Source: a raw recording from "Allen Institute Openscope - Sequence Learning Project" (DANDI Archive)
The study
Head-fixed mice on a running wheel passively watched three 2 s greyscale natural movie clips (A, B, C) while a multi-plane two-photon microscope imaged four visual cortical areas at two depths each. Random-order sessions came before and after training in the fixed order A-B-C. The study asks whether cortical neurons come to predict a learned sequence, and whether this is common to several areas.

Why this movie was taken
It is one of many recordings, an excerpt of a training session (repeats 109-119 of 500, 11 min in; 4 earlier training sessions) in awake mouse 703102 (female, 143 days, Cux2-CreERT2;Camk2a-tTA;Ai93), not chosen for its content. GCaMP6f in upper-layer excitatory neurons of primary visual cortex (V1), 269 µm deep, brightens when a cell fires. Left: fluorescence, fixed contrast. Right: same field as dF/F against each pixel's median in this clip, 0% black to +41% white; flickering speckle is noise. There are 142 frames over 59.32 s, about 0.42 s apart, each averaging 4 raw frames; 1.21 µm per pixel. Motion-corrected by the authors, cropped, shrunk and smoothed; bleaching uncorrected. Clips run back to back: A starts at -1.2, 4.8, 10.8 s and so on about every 6 s, with B 2 s and C 4 s after each A. Recorded running speed is 0 throughout.

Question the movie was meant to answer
Which cells, if any, change brightness during the repeated sequence, when, and is their timing related to particular clips?

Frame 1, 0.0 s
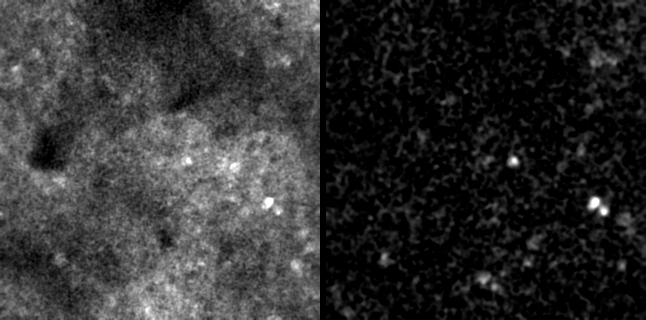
These are upper-layer excitatory neurons of V1, which receive visual input from layer 4 and from neighbouring and higher cortical areas. When a neuron spikes, calcium enters and GCaMP6f brightens; in other work its signal rises within about a tenth of a second and fades over several tenths or longer, so it trails firing. The bodies sit in a hazy weave of dendrites and axons, which probably gives much of the diffuse glow. The compact dark patches are probably blood vessels, and the broad dark zone perhaps the shadow of a vessel above.

The experiment probes whether cells follow the content of clips A, B and C or, after training, their predictable order. Here the order never varies, so timing locked to one clip could reflect either. The mouse is not running, which removes one source of changing gain, though arousal may still vary.

Now, 1.2 s into A, activity is sparse. Two adjacent spots and one separate spot stand well above their own clip medians, also visible in raw fluorescence, with weaker rises elsewhere. The pair could be two neighbouring cells, or a cell body and a process. These may be responses to A, but one frame cannot exclude spontaneous firing; recurrence in later A presentations would test that.

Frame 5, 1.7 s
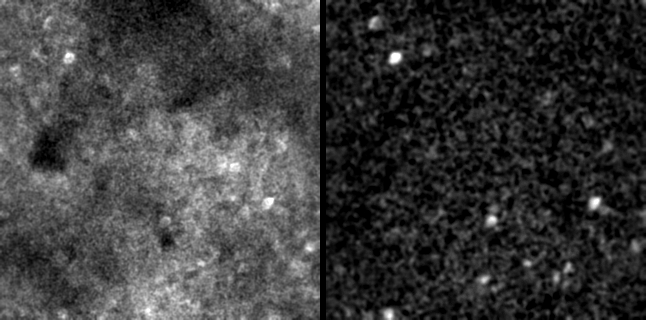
Different neurons take brief turns while one stays active across the change from A to B at 0.8 s. The larger member of the adjacent pair stays bright throughout, strongest around 0.8 s and weaker by 1.3 s. GCaMP6f decay after a strong burst could explain the tail, but the sustained brightness through 0.8 s suggests continued firing. Its small neighbour had mostly faded by 0.4 s, which favours two separate cells over a body and its process.

The other cell active at 0.0 s also fades within about a second. Others flash for roughly a single frame at 0.4 and 0.8 s, and by 1.3 s little but the persistent cell remains. At 1.7 s, 0.9 s into B, a new group lights up, including a strong cell far from the pair and one beside a small dark vessel-like patch. This turnover fits sparse responses to successive moments of the movie, but spontaneous firing remains possible until later repeats. The faint field-wide rise at 1.7 s may be neuropil activity or a small focus shift.

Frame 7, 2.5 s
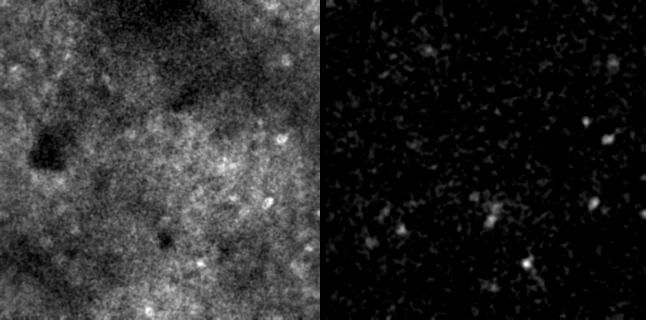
Successive small groups of neurons carry the activity through the second half of B. The strong cell far from the pair has largely faded by 2.1 s, as a close neighbour and two cells in another part of the field light up. By 2.5 s that neighbour is nearly silent and the other two are dimming, so these are brief bursts followed by calcium clearance. The cell beside the vessel-like patch stays active longer, peaking around 2.1 s.

In the original pair, the smaller member brightens at 2.1 s while the larger weakens, then fades as the larger persists, further evidence for two separate cells. At 2.5 s another cell lights up with a faint tail, probably a dendrite filling with calcium.

The diffuse signal falls across the field at 2.5 s, from reduced neuropil activity or a small focus shift, so part of the cells' dimming may be shared. C has not yet begun, so none of this is a response to its onset; a link to B still needs repeats.

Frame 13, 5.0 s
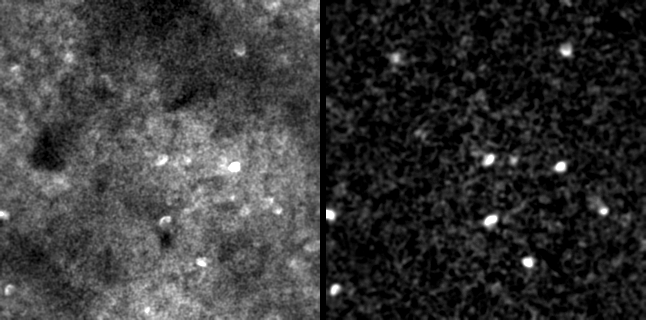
A small set of neurons takes over during C, then a broader group becomes active as A returns, consistent with sparse population coding of a changing scene. One cell jumps to strong brightness at 2.9 s, about 0.1 s after C begins. It dims slowly but remains bright into A, too long for one brief burst, so it probably keeps firing. Its neighbour brightens by 3.4 s and fades by 5.0 s, while two cells elsewhere flash early in C. The cell that had the dendrite-like tail nearly goes silent by 3.8 s, then reactivates at 4.2 s: it fires in both B and C.

At 5.0 s, 0.2 s into A, several cells appear abruptly, fitting a visual onset response. However, two others, including the cell beside the small vessel-like patch, already rise at 4.6 s. Late C drive, anticipation or chance could explain this, though each frame's averaging blurs timing by up to 0.4 s. Further repeats must separate these.

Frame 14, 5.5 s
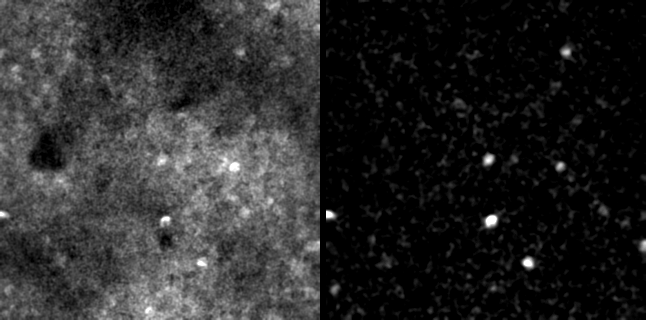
About half of the group active just after A began is falling quiet, while the rest keeps firing or clears calcium more slowly. At 0.7 s into A, one cell near the field edge has dropped by about half, another in the opposite upper part is back at baseline, and a cell right of centre has also dimmed: probably brief bursts that are ending. The cell beside the small vessel-like patch instead brightens further, to its strongest so far, and the cell that began early in C, the tailed cell and one at the margin hold nearly steady. The vessel-side cell began rising in late C, so its signal spans the C-to-A change, and its gain now means continued spiking. One cell at the field margin newly brightens.

The diffuse glow falls, so some of the dimming is shared, through less neuropil activity or a focus shift. A few cells looked stretched in the same direction at 5.0 s and are rounder now, so slight brain movement may have affected the apparent onset group. The first frame was 1.2 s into A, so recurrence cannot yet be judged at matching phase.

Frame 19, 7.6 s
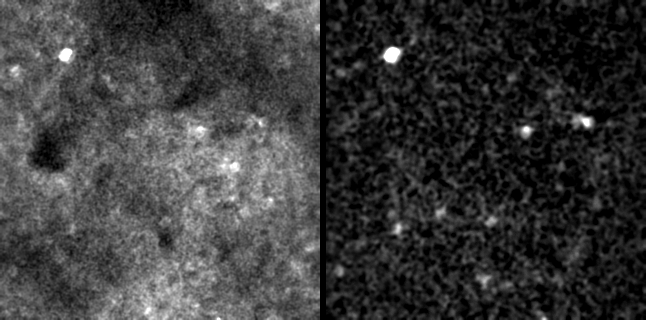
V1 activity nearly empties out late in A, then a different set of neurons is recruited early in B. By 5.9 s most of the earlier group is near baseline. The cell beside the small vessel-like patch stays bright to 6.3 s, then fades by 6.7 s, probably as spiking stops and calcium clears. Other cells flash briefly, including one at the field edge just before B.

At 7.2 s, 0.4 s into B, a previously silent cell turns on strongly and intensifies by 7.6 s, fitting a response to early B. It lies only about 5 µm from the strong cell seen 0.9 s into the first B, but consistently to one side of it, so they are probably two overlapping neighbours. A second cell rises with it, and an adjacent pair of spots follows.

At matching phases of the first repeat, one cell stayed bright across the A-to-B change; none does now, so that activity was not reliably clip-locked. The field-wide rise at 7.6 s, however, echoes that at 1.7 s, hinting at B-driven neuropil, though focus shift remains possible. The vessel-side cell also begins a faint rise, weaker than at 1.7 s.

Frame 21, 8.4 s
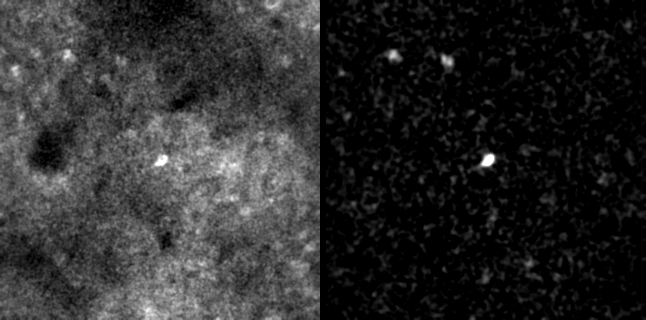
Late in B, the active set shrinks and hands over to one strongly firing neuron. The strong early-B cell dims stepwise at 8.0 and 8.4 s, as expected once spiking stops and calcium clears. The adjacent pair fades more slowly than the lone cell near it, which is already silent by 8.0 s. A cell near the field margin flashes only at 8.0 s, while another, not far from the early-B cell, rises from faint to moderate.

At 8.4 s, 1.6 s into B, a central neuron jumps from baseline to strong brightness with a short tail, probably a proximal dendrite. It is the cell that came on at 2.9 s, just after the first C began, and stayed bright into A. It has now fired in two successive cycles, but started about half a second earlier in the sequence, so its timing recurs only loosely. The tailed cell of 2.5 s is a different neuron, and is silent now. The diffuse glow falls at this phase, again as at 2.5 s, fitting B-driven neuropil, though focus shift is not excluded. The vessel-side cell's faint rise dies out by 8.0 s, near when it peaked in the first B: its response is unreliable.

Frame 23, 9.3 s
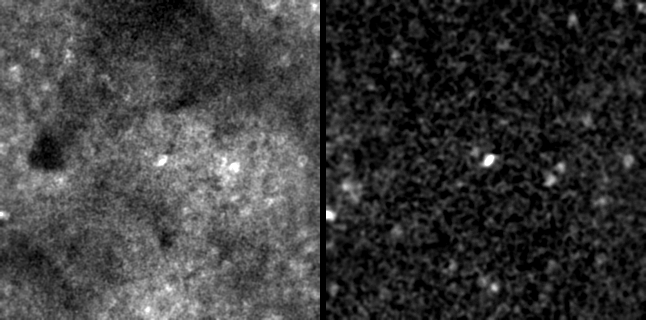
One neuron carries firing from late B into C, while a new group joins early in C. The central cell stays strongly bright through the change at 8.8 s and is only slightly reduced by 9.3 s, probably through continued spiking, although slow calcium clearance after an intense burst could contribute. It was also strongly bright 0.5 s into the first C. The two other late-B cells fade to near baseline, consistent with bursts that have ended.

At 9.3 s, 0.5 s into C, a cell at the field margin appears abruptly; the same cell spanned the previous C-to-A change, coming on up to a second or more later within C. An adjacent pair rises weakly. Fainter signal also spreads beneath the large vessel-like patch, where a small spot had already risen at 8.8 s, as the same spot did more strongly at the start of the first C. These partial recurrences fit C-related drive, but with loose timing, and chance is not excluded after two cycles.

The diffuse signal now rises early in C too, so it is not exclusive to B. Input after any clip change could explain it, with a small focus shift as an alternative.

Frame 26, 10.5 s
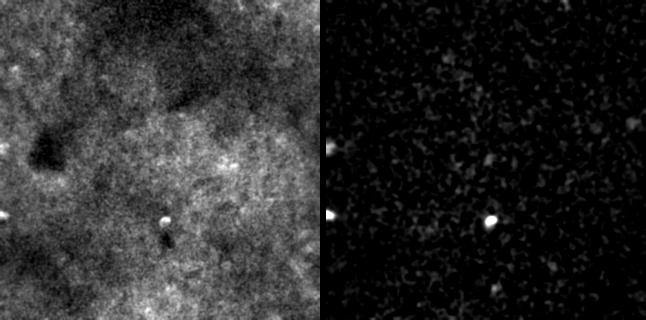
Two neurons now carry most of the strong firing through late C, as the other active cells drop out. The central late-B cell weakens slightly by 9.7 s, then falls sharply by 10.1 s and is almost at baseline by 10.5 s, so its spiking has probably ended and calcium is clearing. At 9.7 s, 0.9 s into C, the cell beside the small vessel-like patch jumps from baseline and stays strongly bright. The margin cell that joined at 9.3 s also stays bright, probably through repeated spiking. Another cell flares at 9.7 s and fades over the next second, while a second margin cell appears at 10.1 s.

The vessel-side cell also became active late in the first C, before A, but about 0.8 s later in the clip. This suggests loose recurrence, from C content, anticipation or chance, but not precise timing. Diffuse signal falls at 10.5 s, now late in C as well as B, so reduced neuropil activity is not B-specific; focus shift remains possible.

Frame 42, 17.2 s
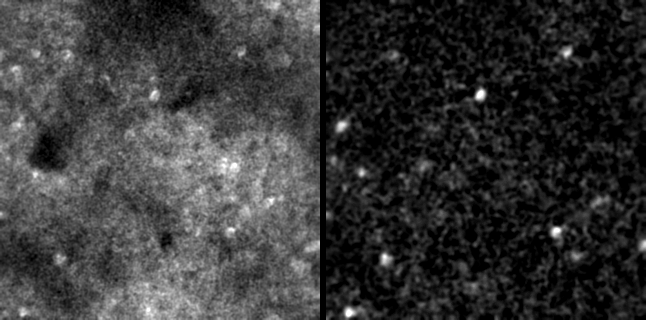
V1 fires sparsely through the rest of this A-B-C cycle, then recruits a scattered group as A returns. At 17.2 s, 0.4 s into A, at least seven cells are clearly bright, whereas few were at 15.1 and 16.0 s. A broad group also appeared 0.2 s into A at 5.0 s, so a population response to A onset gains support, but none appears at the intervening A: at 10.9 and 11.4 s almost no cell is newly active. The response is therefore unreliable.

Single cells vary too. The vessel-side cell fades by 11.8 s and is silent at 15.1, 16.0 and 17.2 s, although it was strong at 5.0 s, so its earlier late-C activity now looks less like anticipation. The tailed cell fires strongly at 11.8 s, 1.0 s into A, later than its previous late-C start. The central late-B cell shows no comparable signal at 15.1 s, which weakens the case for clip-locked timing. The brighter margin cell is active 1.2 s into C again, but it also fired late in A at 12.6 s, so it is not C-specific.

The diffuse signal rises again about 1 s into B, at 13.9 s, for the third B running, which favours B-driven neuropil, and again early in A.

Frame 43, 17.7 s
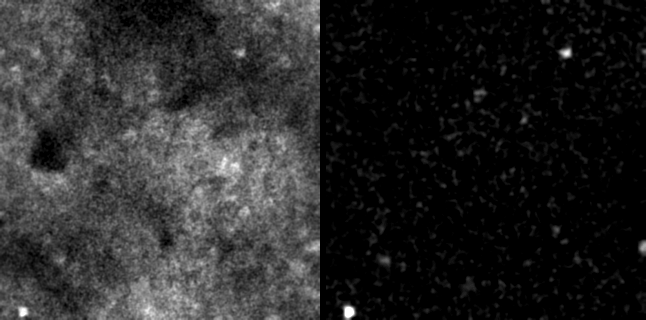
The brief group response early in A is collapsing, leaving three neurons clearly active 0.9 s into the clip. The cell in the lower corner brightens further in raw fluorescence as well as dF/F, so it has probably kept spiking. The cell beneath the broad vessel shadow stays strong, and one at the opposite margin dims but persists. At least five others fall to faint traces or background within one frame, consistent with short bursts whose calcium is quickly cleared.

The same sequence, many cells soon after A begins and then a smaller set of survivors, occurred at 5.0–5.5 s, which adds support for a transient population response to A onset when it occurs, though not for reliable participation by particular cells. The cell beneath the vessel shadow is an exception: it was active at both. Diffuse signal also drops sharply, probably from less neuropil activity, so some dimming is shared. The surrounding tissue pattern keeps its position, so brain movement is unlikely to have made the group. The lower-corner cell's rise against this fall is further evidence of real firing.

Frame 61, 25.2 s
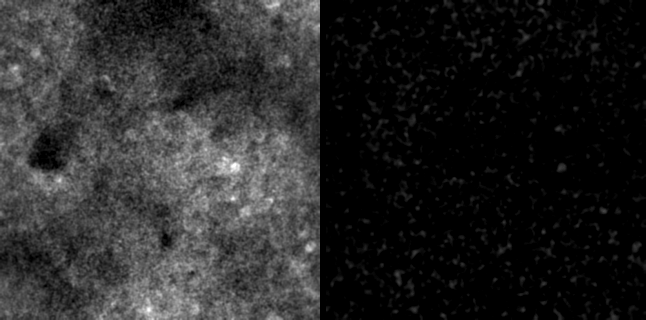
V1 activity peaks as A gives way to B, then thins to near silence by the next early B. At 18.9 s, around the A-to-B change, a cell that had begun to brighten at 18.5 s fires strongly, with another at the lower margin. It is the strong cell of 1.7 s in the first B, now firing earlier and starting before B. A neighbour of the lower-corner cell also fires, while that cell itself has nearly faded. The lower-margin cell alone is still strong at 20.2 s, probably through continued spiking; a weaker cell near the upper corner stays active into C. A cell under the broad vessel shadow is strong at 21.5 s, 0.7 s into C, and another deep in the field fires in two bouts, at 21.9 and 23.1 s.

Only two or three cells are bright 0.3 s into A at 23.1 s, so the onset group is weak here. At 24.0 s, 1.2 s into A, the first frame's active pair does not recur, but two other cells, on opposite sides of the field, are faintly active at 24.0–24.4 s; both also fired at 12.2 s, 1.4 s into A. 25.2 s, 0.4 s into B, lacks the strong early-B cell of 7.2 s. Diffuse signal rises about 1 s into B again, at 19.8 s, then stays fairly raised through C.

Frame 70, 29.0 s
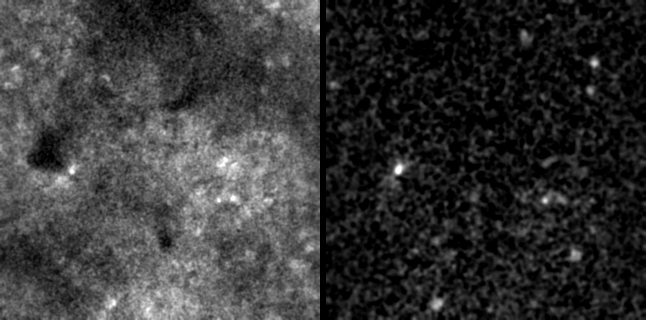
V1 cell bodies stay nearly silent through most of B and C, then a scattered group is recruited just as A returns. At 29.0 s, 0.2 s into A, at least six cells stand out, none clearly active at 28.6 s; the strongest lies against the large vessel-like patch and is bright in raw fluorescence too. Similar groups at 5.0 and 17.2 s, both early in A, strengthen the case for a population response to A onset, though it was nearly missing at 10.9 s and weak at 23.1 s, and the cells differ. Diffuse signal also rises, probably neuropil input, since the tissue pattern does not move.

The one strong earlier event is at 26.1 s, 1.3 s into B, when a margin cell brightens with a weaker neighbour, then dims sharply by 26.5 s, as after a brief burst. The same margin cell was active 0.7–1.1 s into the previous-but-one B, at 13.5–13.9 s. The diffuse signal rises strongly at 25.7–26.1 s, about 1 s into B as in every B so far, although few cell bodies fire.

At 26.5 s, 1.7 s into B, the central late-B cell is silent again, further weakening its clip-locking. The quiet at 28.6 s gives no sign of anticipatory firing before A.

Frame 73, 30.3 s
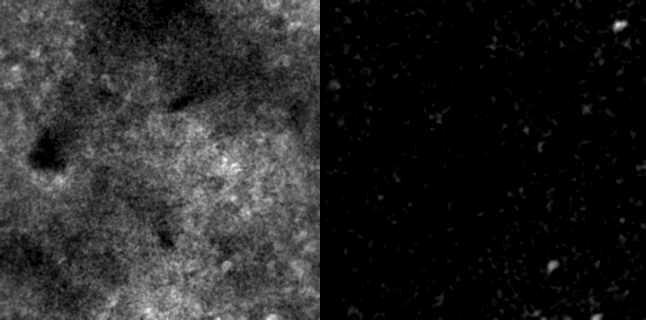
The neurons recruited as A returned fall silent within about a second, and a few others take brief turns through the rest of the clip. The cell against the large vessel-like patch, strongest at 29.0 s, dims by 29.4 s and has only a faint trace left at 29.9 s, probably calcium clearing after a burst. The lower-margin cell instead brightens at 29.4 s before fading, so not every cell peaks at onset. Another cell turns on only at 29.4 s, stays bright at 29.9 s and is nearly silent by 30.3 s, when two or three different cells appear 1.5 s into A.

Two of these late cells, on opposite sides of the field, also fired at 12.2 s and faintly at 24.0–24.4 s, 1.2–1.6 s into A, and one of them at 18.5 s. They are so far the best candidates for single cells locked to a moment of clip A.

The early group and rapid collapse repeat those at 5.0–5.9 and 17.2–17.7 s, supporting a transient but irregular population response to A onset. Diffuse signal falls steadily without the tissue pattern shifting, so less neuropil activity probably adds to the shared dimming. The late cells brighten against that fall, which points to real firing.

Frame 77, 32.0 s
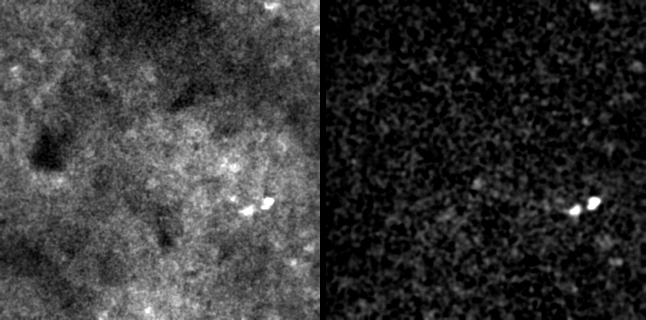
V1 hands over from the late-A cells to two neighbouring neurons that fire strongly through the first half of B. The cells active at 30.3 s are back near baseline by 30.7 s, when the first neighbour switches on with a short tail, probably a proximal dendrite. That is about 0.1 s before B by the label, so late-A drive, chance or anticipation are possible, though frame averaging prevents excluding B itself. The second, only faint at 30.7 s, is clear 0.3 s into B and becomes the brighter by 32.0 s. Their staggered timing indicates separate cells, and both strengthen in raw fluorescence too, so repeated spiking is likely. A bright cell at the upper margin peaks at 31.6 s, then fades.

The second neighbour is the larger member of the pair seen at 0.0 s, which also fired through the first B. It has not done so in the Bs between and flared once in C, at 15.6 s, so B drives it at most occasionally; the first neighbour has no earlier strong B response. Diffuse signal rises at 31.6–32.0 s, about 1 s into B, as in all five earlier Bs. That regularity makes B-driven neuropil much more likely than a focus shift.

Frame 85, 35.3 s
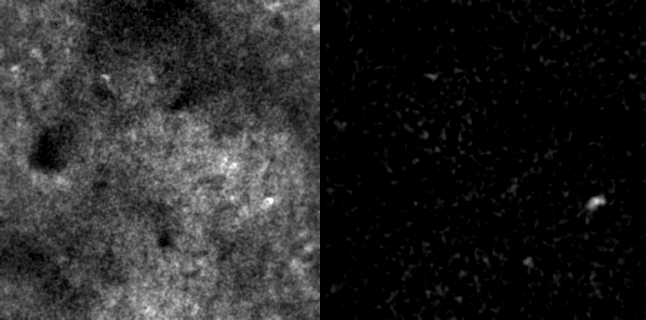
One neuron keeps firing in separate bouts while the rest of this V1 population stays almost silent through most of C. The brighter neighbour of the pair remains strong at 32.4 s, is weak by 33.2 s, then brightens sharply again at 33.7 s, 0.9 s into C, while the diffuse signal is low. Slow calcium clearance cannot explain that rebound, so it has probably spiked again. It then weakens but remains visible into A: it was active in B, C and A, so it is not specific to one clip. Its neighbour fades by 33.2 s, and a lower-margin cell flashes mainly at 32.4 s.

At 34.5 s, 1.7 s into C and before A, the tailed cell of earlier cycles jumps from silence to strong brightness and is still bright at 34.9 s. It also began late in the first C, at 4.2 s, though not in the cycles between. Late-C content, anticipation of A or chance could drive it.

At 34.9 s, 0.1 s into A, only two cells newly brighten, moderately, and by 35.3 s little remains. This is much smaller than the groups at 5.0, 17.2 and 29.0 s, so the A-onset response varies in size. At 35.3 s the persistent cell looks stretched because a small adjoining spot lights beside it, probably a neighbour or process, since the tissue has not moved.

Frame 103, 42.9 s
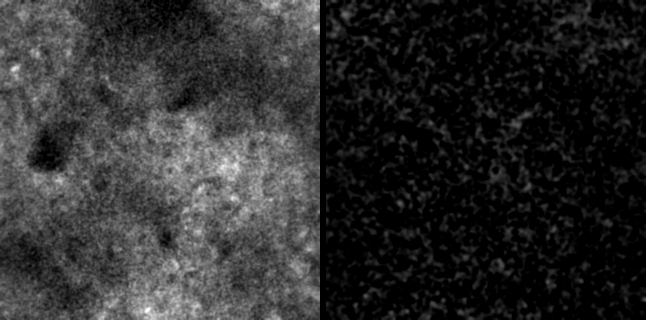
V1 goes through one of its quietest stretches, with almost no strongly firing neuron for most of a cycle. The persistent cell, still bright at 35.3 s, is at baseline by 36.6 s, late in A, so its spiking has probably stopped and its calcium cleared; the tailed cell returns briefly at 35.8 s. Only weak to moderate spots follow: one beside the large vessel-like patch at 36.6–37.0 s, a lower one at 38.3 s and one at the upper margin at 40.0 s.

At 41.2 s, 0.3 s into A, a modest group appears: a lower-margin cell is strongly bright with a weaker one beside it, plus a few others, and most have faded by 41.7 s. The two adjacent spots are separate neurons, since each has fired without the other, at 29.4 and 32.4 s. This fits a small A-onset response slightly later than some earlier ones. At 42.1 s, 1.2 s into A, a faint late-A pair reappears on opposite sides of the field, the same two cells seen at 12.2, 24.4 and 30.3 s.

Diffuse signal is low late in A, rises across the field 0.6–1.0 s into B, eases by the start of C and is low again at 41.7 s. It has now risen at this phase in every B, which strongly supports B-driven neuropil input, even when almost no cell body fires.

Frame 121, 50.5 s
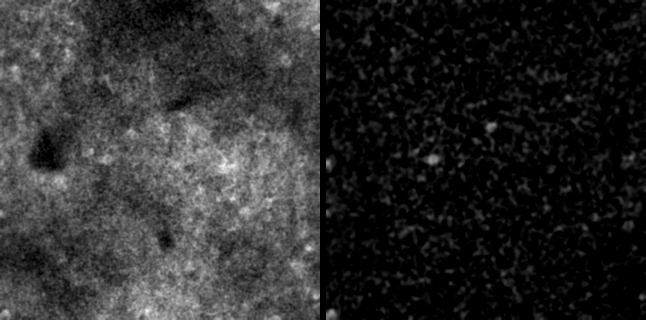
V1 moves between brief scattered groups and near-silence. At 43.8 s, 0.9 s into B, at least six cells are bright together, the strongest near the lower margin, and most have faded by 44.6 s, so B can recruit a group as A does. One of them, in the upper part of the field, was already bright at 43.3 s, 0.4 s into B. By 45.4 s, 0.6 s into C, a cell near the large vessel-like patch and another near the small one have taken over; the latter lies about 40 µm from the vessel-side cell followed earlier, so it is a different neuron. A hazy local patch, perhaps dendrites and axons, also brightens.

At 46.7 s, 0.1 s before A, the field is nearly silent, so no sign of anticipatory firing. At 47.1 s, 0.2 s into A, a few cells light up in a row, and at 47.5 s another becomes strong and stays so at 48.0 s. That cell also fired at 29.4–29.9 s, 0.6–1.1 s into A, so it has recurred at the same phase in two repeats.

At 49.6 s, 0.7 s into B, the upper cell of 43.3–43.8 s fires strongly again, with a lower-corner and a margin cell that also fired together at 18.9 s. Diffuse signal rises in both Bs, at 44.2 and 49.6 s, to nearly the same level.

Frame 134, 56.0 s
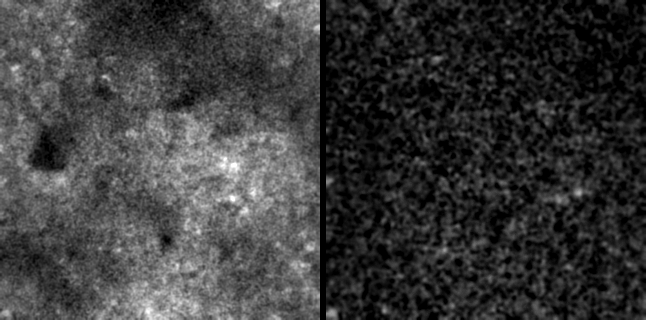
V1 hands activity between a few neurons instead of recruiting a broad group. The two late-B cells are silent by 51.3 s, 0.5 s into C. At 52.2 s, 1.4 s into C, one cell near the upper margin fires strongly with weaker cells elsewhere, and these largely fade by 53.0 s.

At 52.6 s, late in C and about 0.3 s before A, another cell jumps to strong brightness. It brightens further at 53.0 s, 0.2 s into A, so its rise cannot be a response to A onset: late-C content, anticipation or chance remain possible. It was moderately active at 34.9 s, just after A began. A lower-corner cell, faint through C, strengthens at 53.0 s, but few others join, so the A-onset population response is weak here. The first cell dims at 53.9 s and rebounds at 54.3 s, probably through renewed spiking, beside a newly strong upper-corner cell; both are near baseline by 55.1 s.

At 55.5 s, 0.7 s into B, the upper cell active at 43.3–43.8 and 49.6 s fires strongly again, its third B running and at nearly the same phase: good evidence of clip-related timing. Diffuse signal falls late in A, then rises across the field 0.7–1.2 s into B, as in every earlier B, strongly supporting B-driven neuropil.

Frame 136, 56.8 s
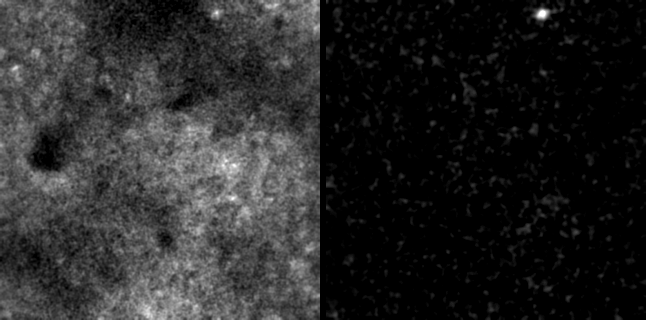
As B ends, one neuron near the upper margin takes over while the rest of this V1 population goes quiet. It is faintly visible at 56.4 s, 1.6 s into B, and strongly bright at 56.8 s in raw fluorescence too, just as C begins by the label. Visual input takes time to reach V1 and GCaMP6f lags spiking, so this rise is too early for a response to C: late-B content, anticipation of C or chance remain possible. A match to earlier upper-margin cells is not established. Another cell flashes moderately at 56.4 s and leaves only a trace by 56.8 s, probably after a few spikes.

Diffuse signal falls sharply across the field at 56.8 s. This late-B decline resembles those at 2.5 and 8.4 s and fits fading neuropil input, but a slight focus shift could contribute. The upper-margin cell brightens against that fall, and its faint start beforehand favours real firing.

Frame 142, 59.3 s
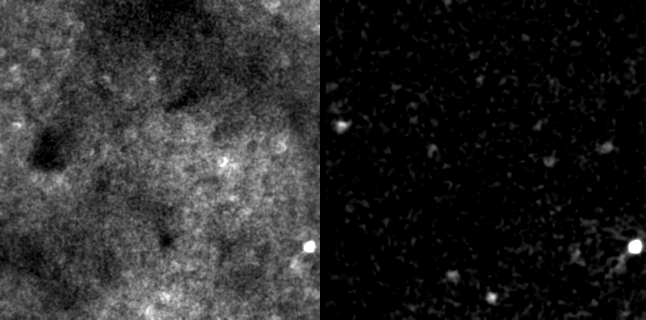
V1 falls almost silent through C, then recruits a small group as A returns. The upper-margin cell is reduced to a trace by 57.2 s, as expected after a brief burst. Only weak spots follow in C, and at 58.5 s, 0.3 s before A, there is no anticipatory firing.

At 59.3 s, 0.5 s into A, a cell at one margin is intensely bright in raw fluorescence too, with haze around it that may be its dendrites filling with calcium. It is the margin cell that fired 1.3 s into B at 26.1 s, so it is not specific to A. A cell at the opposite margin joins; the same cell fired 0.3–0.4 s into A at 17.2 and, more weakly, 41.2 s, but also in C at 45.4 s. A lower-margin cell and a few weaker ones join while diffuse signal falls, which favours real spiking.

Overall, the diffuse rise about 1 s into B is the most reliable signal, present in all ten Bs. Cell bodies are much less regular: groups appear soon after A begins and again in mid-B, varying in size, and a few cells recur at a fixed phase of A or B in some repeats. With order fixed, this recording alone cannot separate clip content from learned sequence.

